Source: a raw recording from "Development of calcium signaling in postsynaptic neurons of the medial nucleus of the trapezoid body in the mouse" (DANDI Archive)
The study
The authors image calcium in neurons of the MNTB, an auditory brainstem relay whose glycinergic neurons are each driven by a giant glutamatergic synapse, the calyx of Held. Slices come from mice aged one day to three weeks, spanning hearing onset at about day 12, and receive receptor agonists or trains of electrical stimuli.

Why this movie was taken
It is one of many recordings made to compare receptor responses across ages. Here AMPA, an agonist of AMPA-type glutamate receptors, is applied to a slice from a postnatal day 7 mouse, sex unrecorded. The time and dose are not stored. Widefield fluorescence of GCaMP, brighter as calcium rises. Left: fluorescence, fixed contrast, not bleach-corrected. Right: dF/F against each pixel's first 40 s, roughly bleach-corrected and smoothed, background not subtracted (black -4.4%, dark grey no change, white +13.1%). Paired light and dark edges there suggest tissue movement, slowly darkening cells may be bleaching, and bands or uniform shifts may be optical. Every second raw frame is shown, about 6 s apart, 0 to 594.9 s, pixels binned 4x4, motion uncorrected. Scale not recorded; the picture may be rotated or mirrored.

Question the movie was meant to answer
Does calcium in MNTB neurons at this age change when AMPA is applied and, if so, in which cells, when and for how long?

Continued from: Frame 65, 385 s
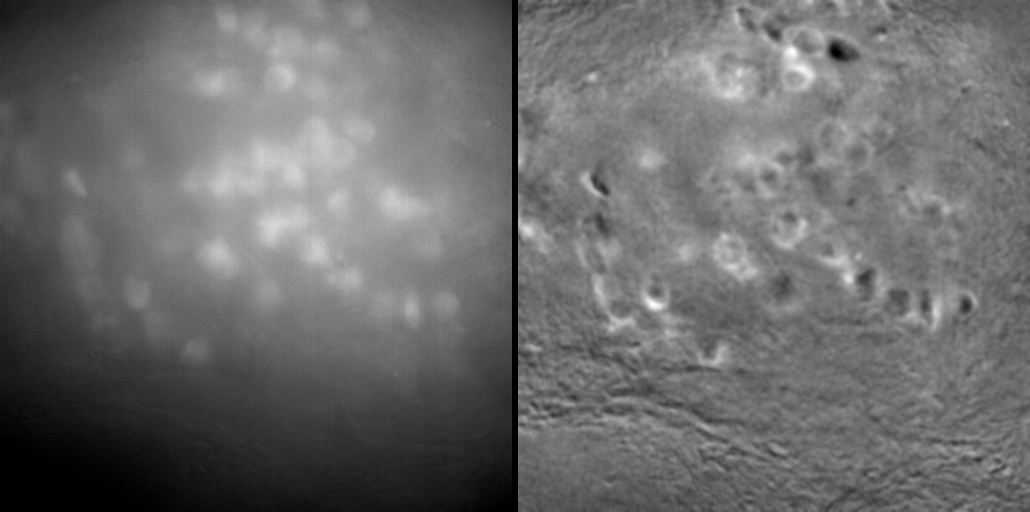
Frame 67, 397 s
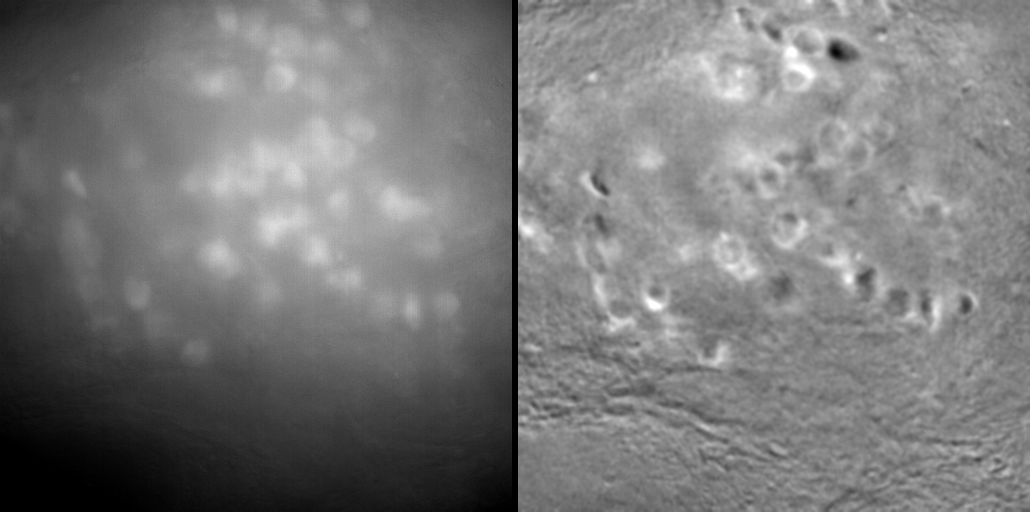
The principal neurons did not visibly change their calcium over these 12 s: no soma brightens or dims by itself, no cell joins late, and the evoked response does not return. The slight lift at 397 s spans neurons and cell-poor tissue alike, strongest in the tissue around the nucleus, so it is optical.

The stability bears on the sparse-side soma I suggested might hold residual calcium. Its interior and rim stay raised without a clear fall. Neurons usually clear a somatic calcium load within seconds to tens of seconds once entry stops, so a real elevation this late would probably need continued entry, perhaps from lingering AMPA, or impaired extrusion. A fixed change in focus or position since baseline explains it more simply, because the rims and paired edges elsewhere are equally steady. Dark interiors along the lower flank likewise neither recover nor clearly deepen.

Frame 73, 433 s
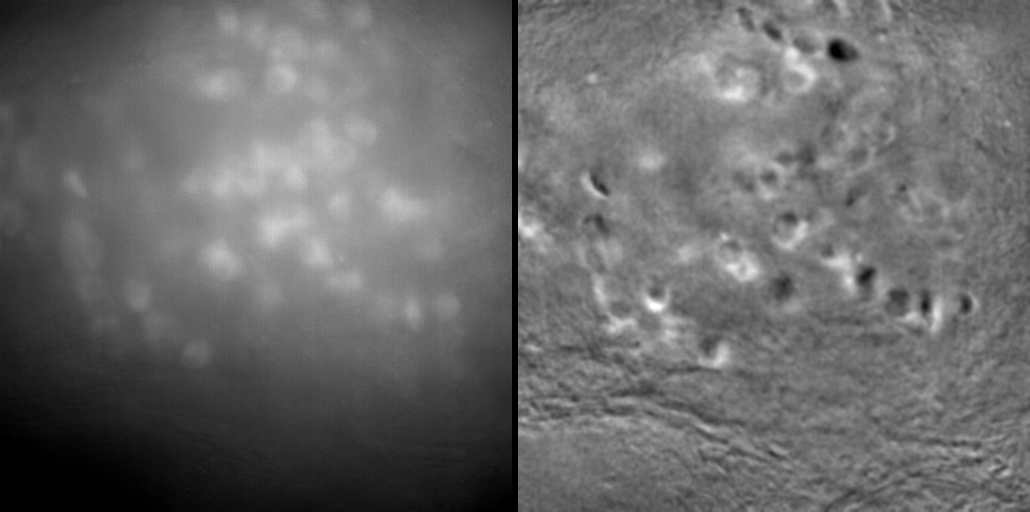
The principal neurons show no new AMPA response, and I see no clear further calcium clearance; the main change is that the tissue carrying them is moving again. From about 409 s, the nearly complete rims in the centre and at the top of the nucleus become lopsided: they fade on one side and persist as crescents on the other, with the same orientation in several cells. Somata in the raw image shift slightly toward the bright side. Swelling, or its reversal, should affect each outline more evenly, so movement, probably with some focus change, now explains most of this pattern, though earlier swelling remains possible.

The sparse-side soma I suspected of holding residual calcium also brightens mainly along that edge while the opposite side dims, weakening that idea. Lower-flank interiors look darker, but the whole field, including cell-poor tissue, dims unevenly after 409 s, so displacement, bleaching and optical change are likelier than calcium falling below rest.

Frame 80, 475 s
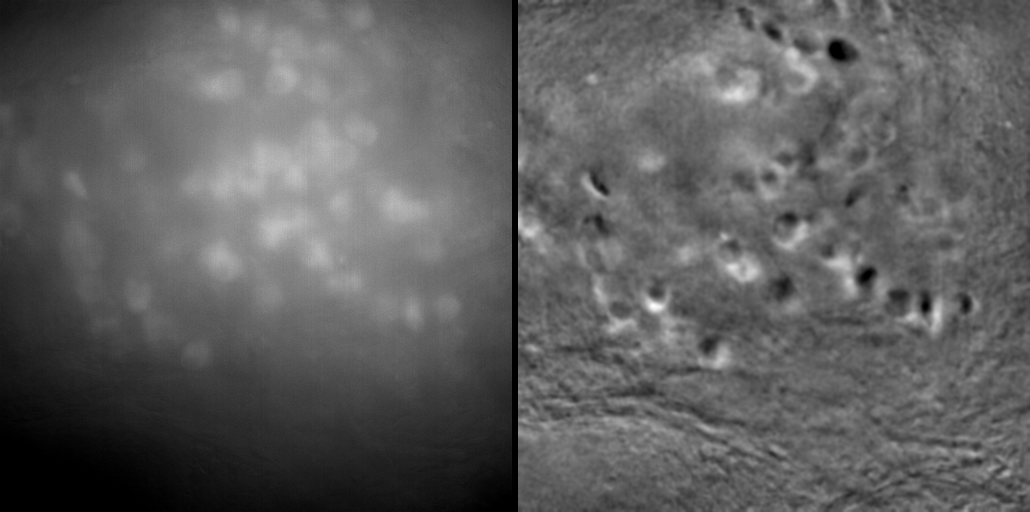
The principal neurons' calcium stays without a new AMPA response: over these 42 s no soma brightens as a whole, and no group of cells rises or clears together. The crescents formed by 433 s keep the same orientation and nearly the same strength, but the tissue is still creeping in that direction, more slowly than before and by only a few per cent of a soma diameter. A slight further darkening along the already dark side of a central soma, one on the lower flank and one on the sparse side fits this residual drift or bleaching better than calcium falling in those cells alone.

The sparse-side soma once suspected of residual calcium keeps its bright edge and dark opposite side, again favouring displacement. The diffuse patch nearby is also steady or slightly weaker, giving no sign of continuing calcium entry in a deep cell. The evoked response therefore still looks like a single, transient episode, but with these offsets a small sustained elevation in individual neurons cannot be ruled out.

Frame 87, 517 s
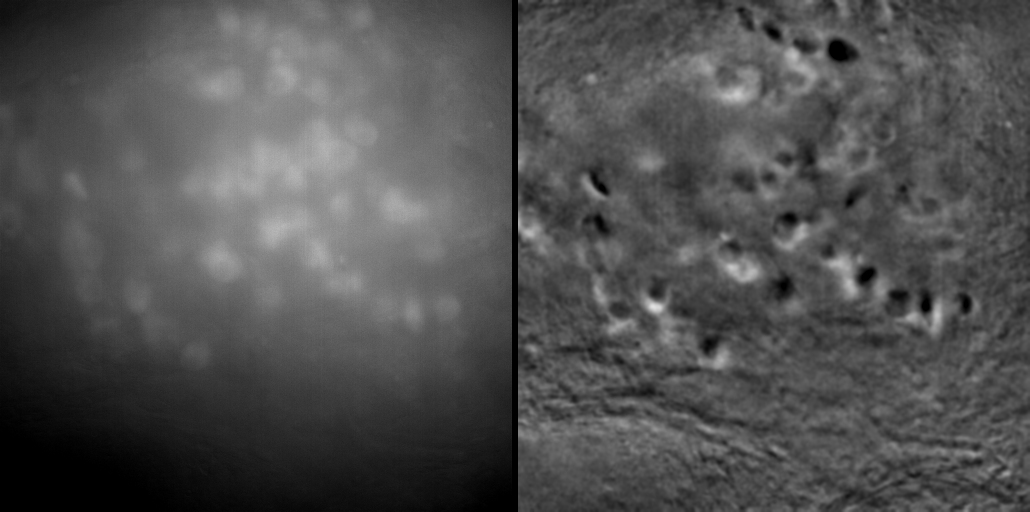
The principal neurons stay in the quiet phase after their single AMPA response: over these 42 s no soma or group of somata raises calcium, and none shows a separate, recognisable clearance. The crescents keep their orientation, so the slice remains close to its shifted position.

The main change is a gradual, uneven dimming that reaches cell-poor tissue as well as somata. Dark interiors, including the isolated soma below the centre, deepen slightly with it, more plausibly through bleaching or an optical change than through calcium falling below rest. The diffuse sparse-side patch does not strengthen and, if anything, fades slightly with its surroundings, so a deep neuron still taking in calcium looks less likely.

If AMPA is still present, receptor desensitisation or channel inactivation could be keeping calcium entry low; if it has washed out, the neurons may simply be at rest. Without a recorded application time, this silence cannot separate the two.

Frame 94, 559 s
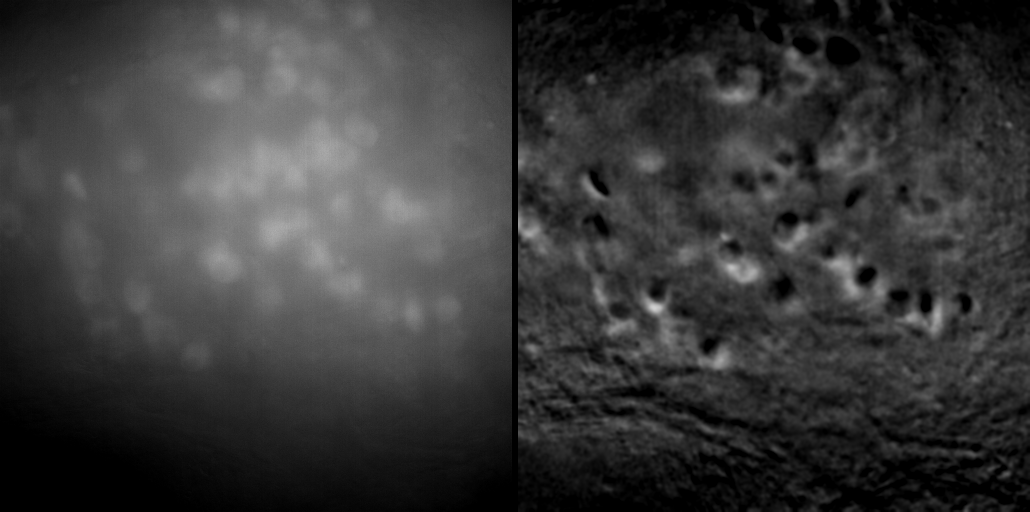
[559 s] The principal neurons stay quiet, with no renewed calcium entry in any soma and no further clearance that can be assigned to a cell or group. The strong dimming at 559 s is optical: it is deepest in cell-poor tissue toward the top and bottom of the field, and a weaker version at 523 s had reversed by 529 s, whereas the crescents and dark interiors keep nearly the same contrast against adjacent tissue throughout. The uppermost somata sink with the tissue around them, so their darkening is not evidence of calcium leaving.

The diffuse sparse-side patch also keeps its contrast with its surroundings, so the slight fading I noted at 517 s does not continue and says little about a deep neuron's calcium. About six minutes after most of the evoked signal faded, no second wave or delayed, progressive calcium overload is visible, although displaced outlines could still hide a small, steady elevation.

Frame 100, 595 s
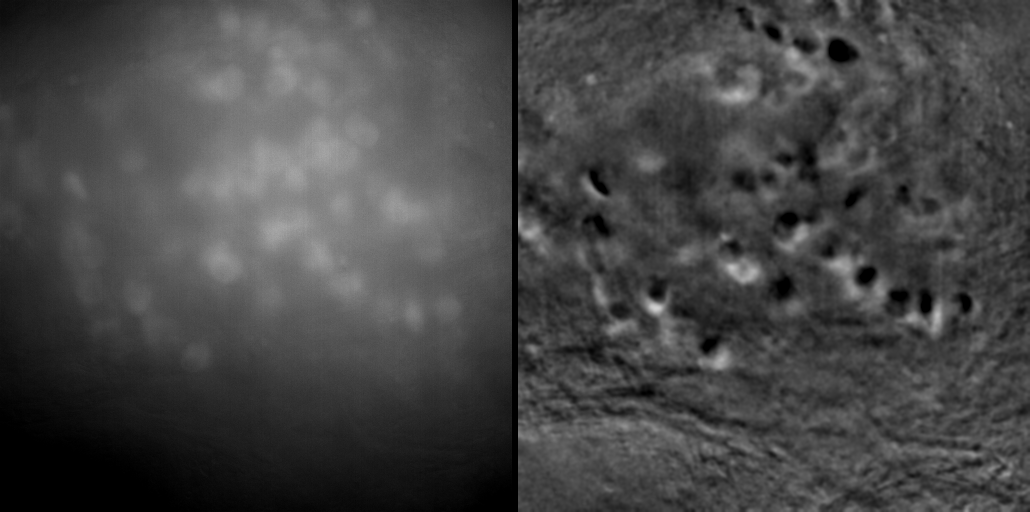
The principal neurons end the recording quiet: from 559 to 595 s no soma raises or clears calcium on its own. The dimming at 559 s reverses by 565 s, returns at 571 s and lifts again, together with the cell-poor tissue, too fast and too widespread for calcium handling and so confirming an optical cause. Crescents and dark interiors keep their contrast, including along the lower flank, so the slice has nearly stopped moving.

Across the movie, about two dozen P7 neurons gave one clear calcium episode. A deep patch on the sparse side rose first, from about 126 s; sparse-side and uppermost somata followed near 150 s, and most responders had joined by 162 s. Contrast peaked at 162 to 168 s, was halved by about 205 s and had mostly gone by 300 s. Receptor desensitisation, channel inactivation or washout could have ended it. Many somata enlarged as the signal faded and did not shrink back, so AMPA may have left them swollen. The final dark interiors cannot be taken as calcium below rest, nor the bright edges as sustained entry, because displacement, dilution and bleaching obscure each cell's true baseline.

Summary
MNTB principal neurons normally come to be driven mainly by glutamate from one calyx of Held. Bath AMPA bypasses the calyx and acts directly on receptors, including those on the soma. Calcium could then enter through voltage-gated channels and through the AMPA receptors themselves, which at this synapse are largely calcium-permeable and almost lack GluA2 before hearing (PMC6961283).

In this P7 slice the filled somata showed no recognisable AMPA response for over two minutes, while some drifted or bleached. A diffuse deep patch on the sparse side of the cluster began to brighten near 126 s. At 150 s calcium rose in a few sparse-side and uppermost somata; by 156 s most responders had joined, and by 162 s about two dozen were raised. Somatic contrast peaked at 162 to 168 s, fell first in the early cells, was halved by about 205 s and had mostly gone by 300 s. Entry was probably overtaken by extrusion as receptors desensitised, channels inactivated or AMPA left. As the signal faded many somata enlarged, leaving rims around dim interiors. No second response followed through 595 s; slice movement, uneven illumination and probably bleaching dominated the later changes.

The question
Partly answered. Calcium clearly rises in about two dozen of some three dozen visible filled cells, presumably because of AMPA: whole somata brighten between 150 and 162 s, by 2 to 7% above the surrounding tissue, without dark partners. The 162 s frame shows this best. The narrow profile on the lower flank probably responds. The outermost soma, one dimming uppermost soma and a few compact bright cells show no clear rise of their own.

The typical soma stays above half its peak for about 50 s, then declines slowly (222 s). Its end cannot be timed exactly, because displacement, swelling and bleaching obscure baseline (433 and 595 s). The surrounding tissue lifts with the response, more near the neurons, and such a lift accompanies the responses in the other agonist recordings examined. Yet this field lifts by a similar amount near 400 s without any somatic response, so it is not purely calcium. Without the application time, a vehicle control or a receptor blocker, latency and drug specificity cannot be established.

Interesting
1. Recruitment was staggered, with sparse-side and uppermost somata leading and the upper centre and lower flank following within about 12 s; early cells also fell first. Agonist entering from the margin is one explanation, but position explains only about a fifth of the spread in timing, so depth or excitability may matter as much. Confidence is moderate for the order, low for the cause. Reversing the flow or puffing AMPA locally, with a co-perfused dye, would separate them.

2. Somata appear to swell. The typical outline kept its area until 144 s, then grew by about 14% by 222 s and 32% by 318 s, with edges nearly as sharp, and did not shrink back. Nearly complete rims appeared with it. A P21 AMPA recording shows similar growth, an NMDA recording from the same mouse much less. Ion and water entry is the likeliest cause, but some cells did not enlarge and an axial shift could contribute. Confidence in swelling is moderate. Volumetric imaging with a calcium-insensitive cell fill, at low chloride or with AMPA receptors blocked, would test it.

3. One uppermost soma, among the brightest at 0 s, began dimming by about 72 s, well before the response, was about 2% below its surroundings at 120 s and did not rise at 150 to 162 s while its neighbour did. It may have left focus, bleached, or started with raised calcium that later fell. Its dimming is clear, but confidence in a physiological cause is low. Ratiometric, motion-corrected imaging with a viability dye and patch recording would distinguish these.

